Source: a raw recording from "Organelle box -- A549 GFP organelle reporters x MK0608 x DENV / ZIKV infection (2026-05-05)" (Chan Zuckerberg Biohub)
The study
Live human lung A549 cells carrying one GFP organelle marker and one mCherry virus reporter are filmed with the antiviral MK-0608 (blocks viral genome replication) or its solvent DMSO, with or without dengue (DENV) or Zika virus.

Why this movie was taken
It is one of 16 fields of well C3: uninfected, 30 µM MK-0608, a no-virus drug control; well C2 is the uninfected DMSO counterpart. Nobody chose it for what it shows. Top left: GFP-TOMM20 (mitochondrial outer membrane), maximum projection that may miss part of the cell depth. Top right: label-free phase, one plane. Bottom left: mCherry pAL40, a DENV infection sensor; from general knowledge, such sensors sit in the endoplasmic reticulum and enter the nucleus when cut by viral protease. Bottom right: merge, GFP green, mCherry magenta. Spinning-disk confocal, 0.353 µm per pixel, four frames at 0, 6, 12 and 18 h after the first; drug timing is not given. Cells can move, divide or detach unseen between frames. Fluorescence is shown at gamma 0.7 with fixed contrast and may saturate; bleaching, drift and focus are uncorrected.

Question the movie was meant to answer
Without virus but with MK-0608, do the mitochondria, the sensor's distribution and the cells change over 18 h, and if so how?

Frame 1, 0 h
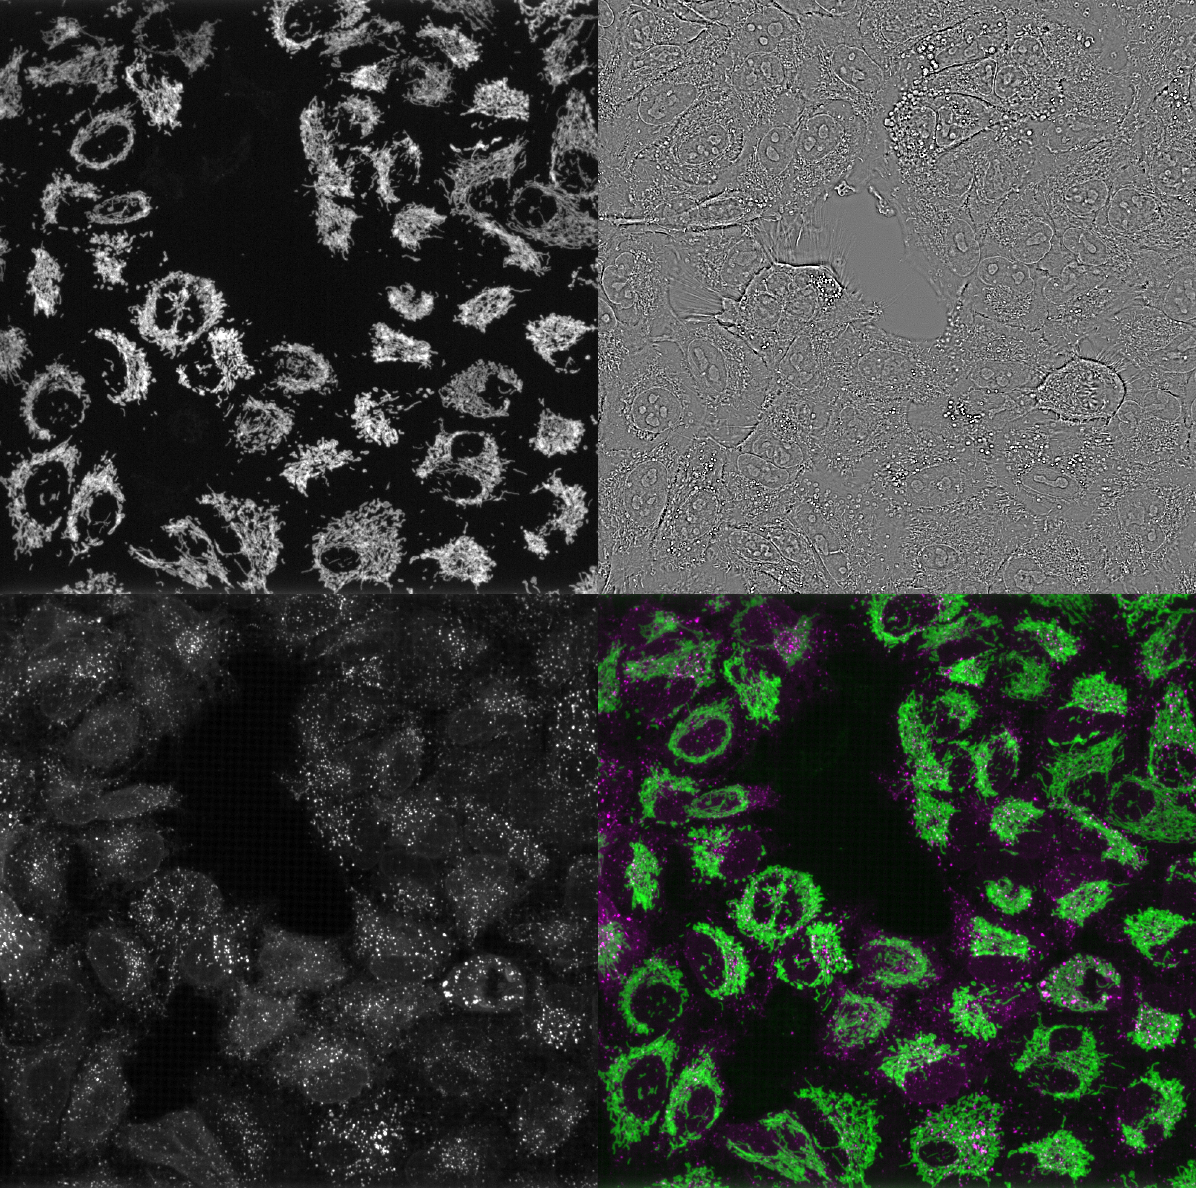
A549 cells, a human lung carcinoma line, form a nearly confluent sheet here. TOMM20 belongs to the import complex on the mitochondrial outer membrane, so GFP-TOMM20 outlines a network that normally balances fusion, fission and transport along microtubules. Cells convert MK-0608, a nucleoside analogue, to a triphosphate that stops viral RNA synthesis. In biochemical assays mitochondrial RNA polymerase can insert the related 2'-C-methyl-ATP, which ends the chain, though far less efficiently than ATP [PMC3499576], so mitochondria are a sensible place to look for toxicity, although TOMM20 reports their shape and mass, not respiration.

The cells look largely healthy at the start: most are flat with clear nucleoli, and their mitochondria form dense tubules around the nucleus with short pieces at the periphery. Some cells have thinner, longer networks and others stubbier ones, so that variation already exists. Phase shows cells in places where both markers are nearly dark, so some cells express little of either; the true opening in the sheet, about 1,000 µm², is only about a quarter of the dark region around it.

The sensor gives a faint diffuse signal plus many cytoplasmic puncta, possibly aggregates or lysosomes, where mCherry resists degradation. Diffuse signal overlaps some nuclei, a baseline that cannot mean infection without viral protease. One cell in the right half is probably already in metaphase: it has drawn up on fine retraction fibres, phase shows a central bar instead of an outlined nucleus, and sensor and mitochondria are excluded from that bar. No DNA label confirms it.

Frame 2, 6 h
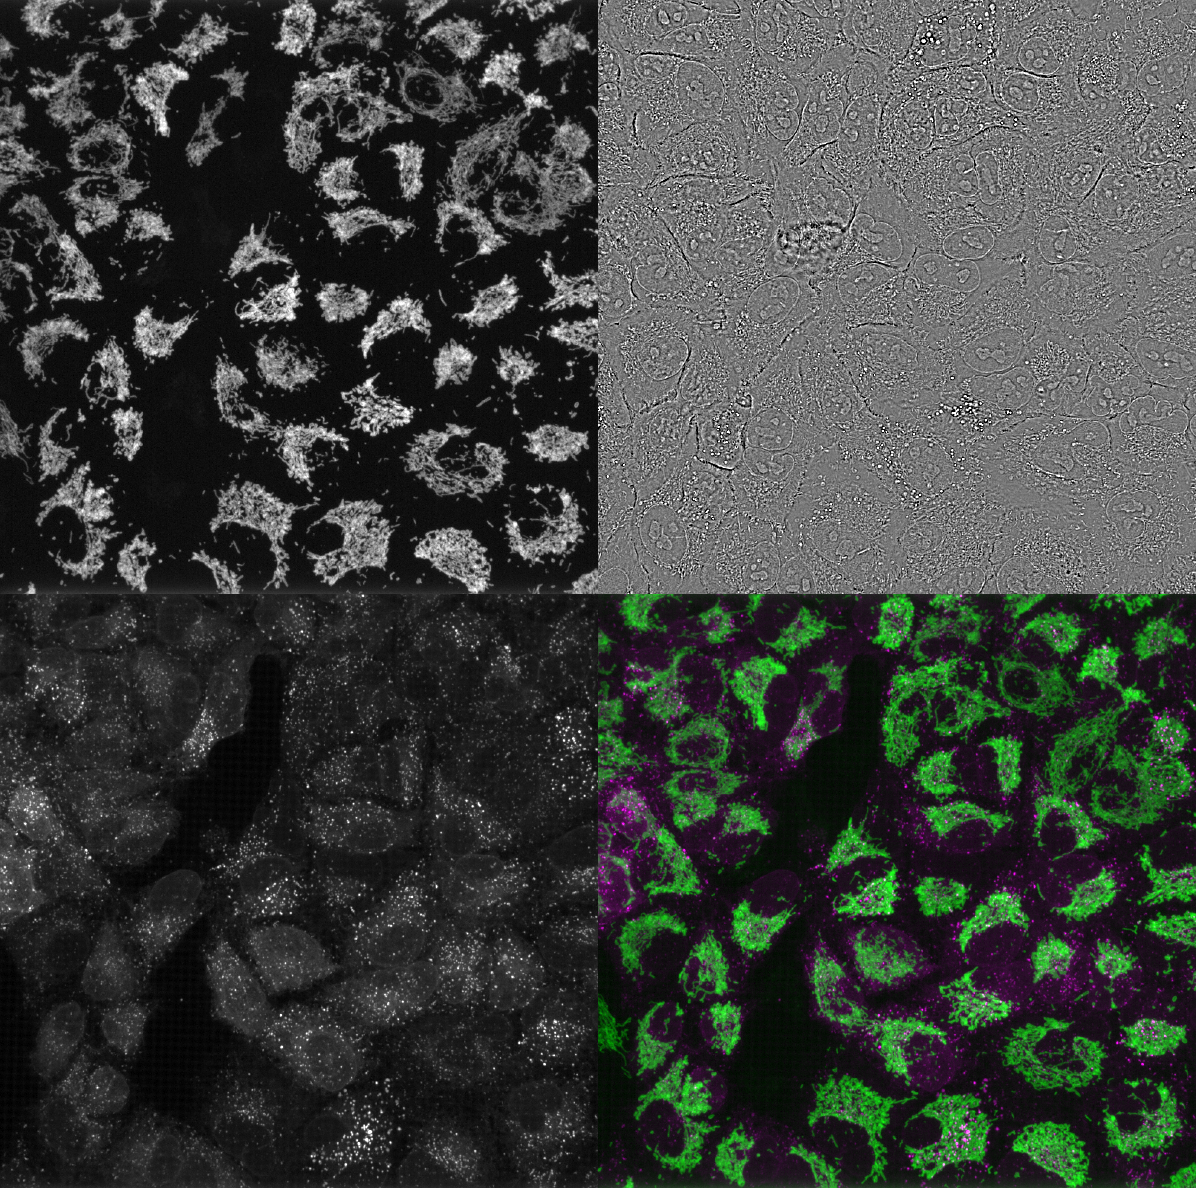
The A549 sheet has closed its opening. In phase, cells now cover the bare patch, and marker-expressing cells have moved into the dark region around it, which shrinks from about 13% to 9% of the field. Epithelial cells typically fill such gaps by spreading and crawling from the edge, so the cells probably still have working actin, adhesion and energy supply. A dense, granular clump now lies near the former gap, among cells with little marker; it could be a rounding or dying cell, or debris.

Mitochondria remain tubular, with no sheet-wide fragmentation or swelling. More networks seem gathered on one side of the nucleus, which could reflect cells polarising or crowding rather than the drug.

The probable metaphase cell is gone. Two compact mitochondrial networks, about 19 µm apart and each with its own sensor puncta, now lie on either side of its place, and phase shows a boundary between them. It has most likely divided, though nobody saw the division itself.

The sensor stays punctate with a faint diffuse pool, including over some nuclei, with no general shift into nuclei, as expected without viral protease. Its bright puncta are about a quarter fewer, while the diffuse pool has not dimmed. Bleaching of the puncta, turnover of their contents or sharing between daughters could explain this.

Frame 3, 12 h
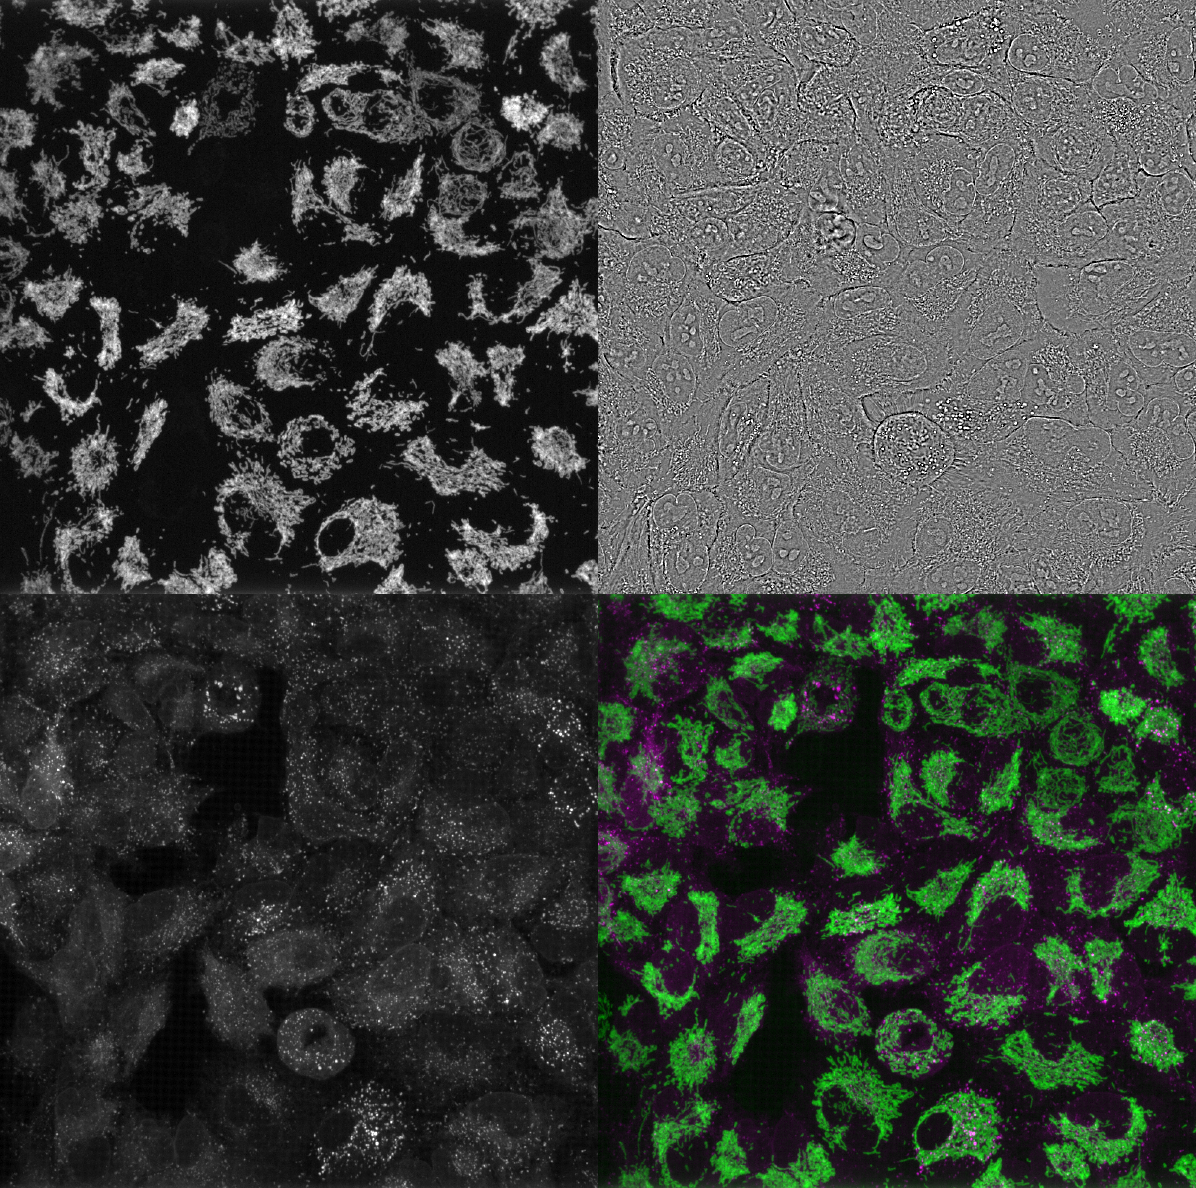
The A549 cells are still entering mitosis after at least 12 h in this well. In the lower middle of the sheet, one cell has rounded up, with fine retraction fibres still anchoring it in phase. Its mitochondria, now short separate rods, ring a clear centre, where the sensor leaves a small dark bar. That is what a spindle with condensed chromosomes would produce, so this is probably metaphase, though no DNA label confirms it. Its sensor looks brighter probably because rounding thickens the cell, not because of viral cleavage. A second cell, beside the upper sensor-dark patch and with weak GFP-TOMM20, may be in mitosis too: short, sparse mitochondria and bright sensor puncta ring a centre that excludes both, although phase shows its outline poorly.

Elsewhere, cells remain motile: neighbours reshape the edges of the two main sensor-dark patches, already nearly separate at 6 h, while their total area changes little. The granular clump persists, now more compact, with a dense body about 13 µm across, which suits a dead or dying cell.

Mitochondria stay tubular in most cells. A few flat cells show shorter, separate rods, but such cells were present earlier. The sensor remains punctate with no general nuclear shift, and its bright puncta have become fewer again while the diffuse pool holds steady.

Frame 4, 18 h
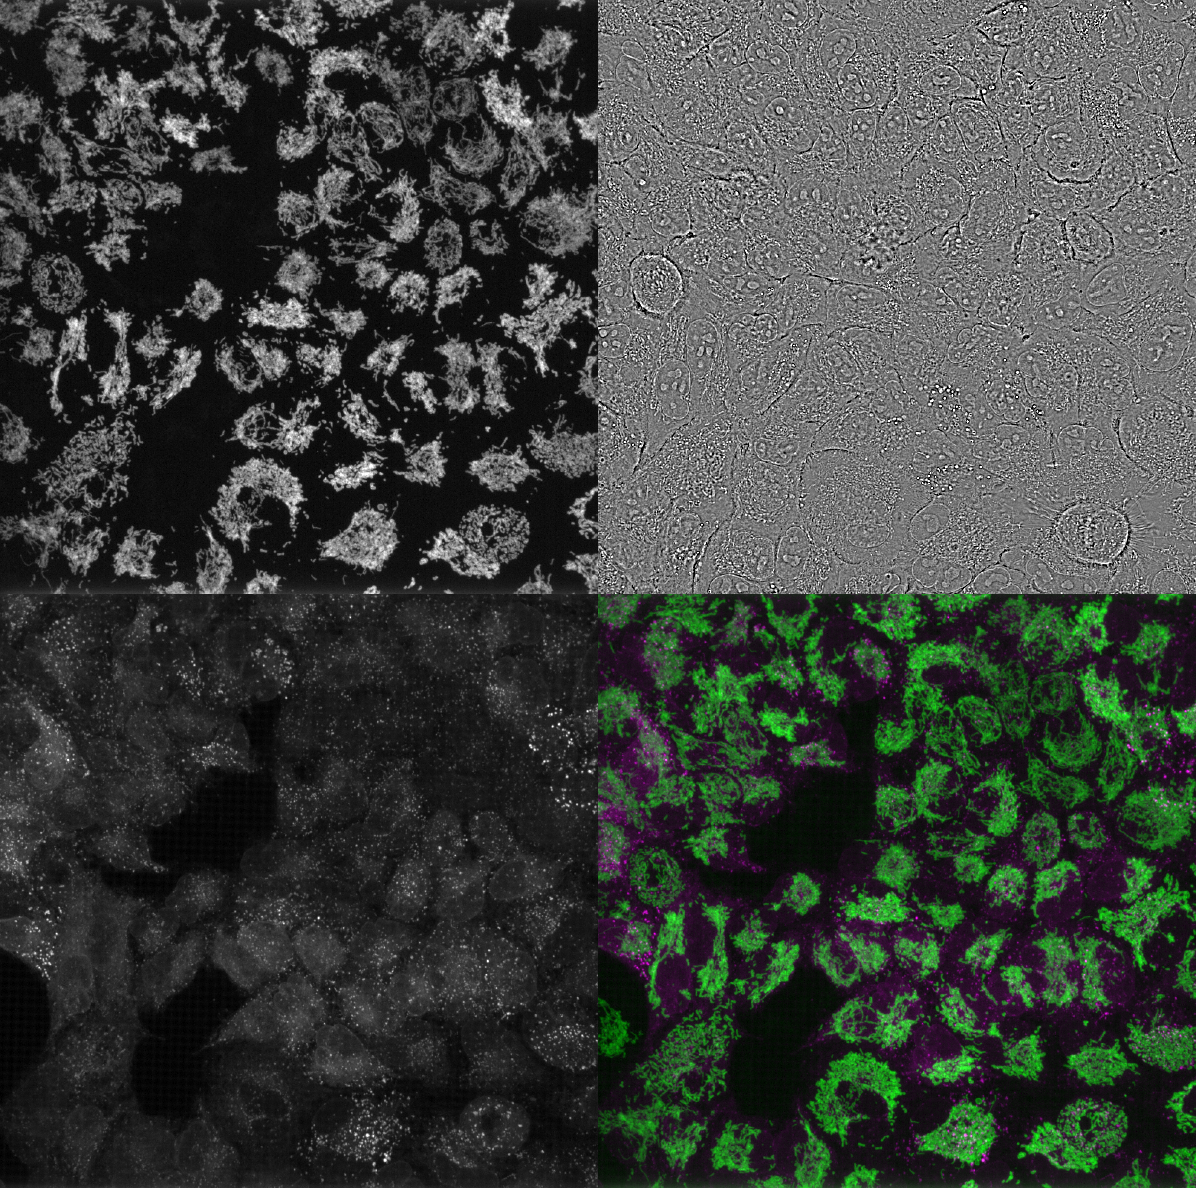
The A549 cells are still dividing at 18 h. The cell rounded at 12 h is gone and smaller mitochondrial networks lie nearby, so it probably finished mitosis, though detachment is possible. Near the place of the second candidate, two cells now share its weak GFP-TOMM20 and bright sensor puncta and may be its daughters. Two other cells have now rounded, one near the left edge and one at lower right, both with short mitochondria. The one at lower right has a central bar in phase, probably a metaphase plate. In other cells, the mitotic kinase Cdk1 with cyclin B phosphorylates the fission protein Drp1, which helps share mitochondria between daughters [PMC7998912].

Some flat cells have loose, separate rods, most clearly a broad one near the left edge, while others, many at upper right, keep long tubules. Both forms were present from the start, and mitochondrial width has not changed, so this is better read as variation between cells than as a shift across the sheet. No network has collapsed. Labelled networks now cover about 43% of the field, against a third at the start, as division and crowding would produce.

The granular clump has loosened, as a disintegrating dead cell might. A cell at the left edge has labelled mitochondria but almost no sensor, so the markers vary independently. The sensor remains mostly punctate without a general nuclear shift, as expected without infection. Its bright puncta are down by about two thirds since 0 h, while the diffuse pool has not dimmed.

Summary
A549 cells are migrating, dividing epithelial cells whose mitochondria fuse, split and move along microtubules. GFP-TOMM20 shows the shape of that network; the uncut sensor should show only a baseline without viral protease. At 0 h the sheet was nearly confluent, with one bare opening of about 1,000 µm², mostly tubular mitochondria, a punctate sensor with a faint diffuse pool, and one cell probably already in metaphase. By 6 h the cells had closed the opening, probably by spreading and crawling, two compact networks lay on either side of the metaphase cell's place, and a dense, granular clump, perhaps a dying cell, lay near the former gap. At 12 h one cell had rounded, with mitochondria around a sensor-dark bar, probably metaphase, and a second cell may also have been in mitosis. At 18 h both were gone, smaller networks lay nearby, and two others had rounded. Labelled networks covered about a third of the field at first and about 43% at the end, which fits division and crowding. Long tubules and short rods coexisted in different cells throughout. The clump had loosened, and cells carrying little sensor persisted throughout.

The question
The movie answers this partly. The cells do change: they close the gap (0 to 6 h), are probably in mitosis at 0, 12 and 18 h, and become more crowded. Mitochondria show no sheet-wide collapse, swelling or change in width; the short rods are clearest in rounded cells and a few flat ones. The sensor shows no general move into nuclei in any frame. Its bright puncta fall by about two thirds while the diffuse pool holds steady, so dimming of the whole sensor does not explain it; turnover, bleaching of the puncta or dilution between daughters might. Three DMSO fields from C2 behave alike: rounded cells appear, labelled area grows by 19 to 39% (19 to 28% in three drug fields), and bright puncta fall by 62 to 64% (47 to 69% with drug). So the trends seen here do not need the drug, and there is no gross toxicity. A few fields from two wells, with different starting density and unknown drug timing, cannot exclude a mild effect, and TOMM20 does not report respiration.

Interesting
1. One cell near the lower edge seems to keep unusually bright sensor puncta at all four times, while puncta fade across the sheet. It may store mCherry in lysosomes, or express more sensor. Persistence is fairly clear, although identity is inferred from position; the cause is a guess. Lysosome dye and frequent imaging would test it.

2. Cells covering the sensor-dark patches remain nearly dark for both markers, while an 18 h left-edge cell has mitochondria but little sensor. Separate silencing or loss of the two reporters is plausible. The mosaic is clear, its cause unknown. Sorting dark cells and measuring transgene copies and transcripts would test it, and such cells could be missed as infected.

3. The rounded cells at 12 and 18 h have short mitochondria, and a few flat cells with separate rods might be recent daughters still rebuilding networks. The first is fairly sure, the second speculative, since such flat cells are present from the start. Imaging every few minutes with a DNA label, in DMSO and drug, would show whether MK-0608 slows that recovery.

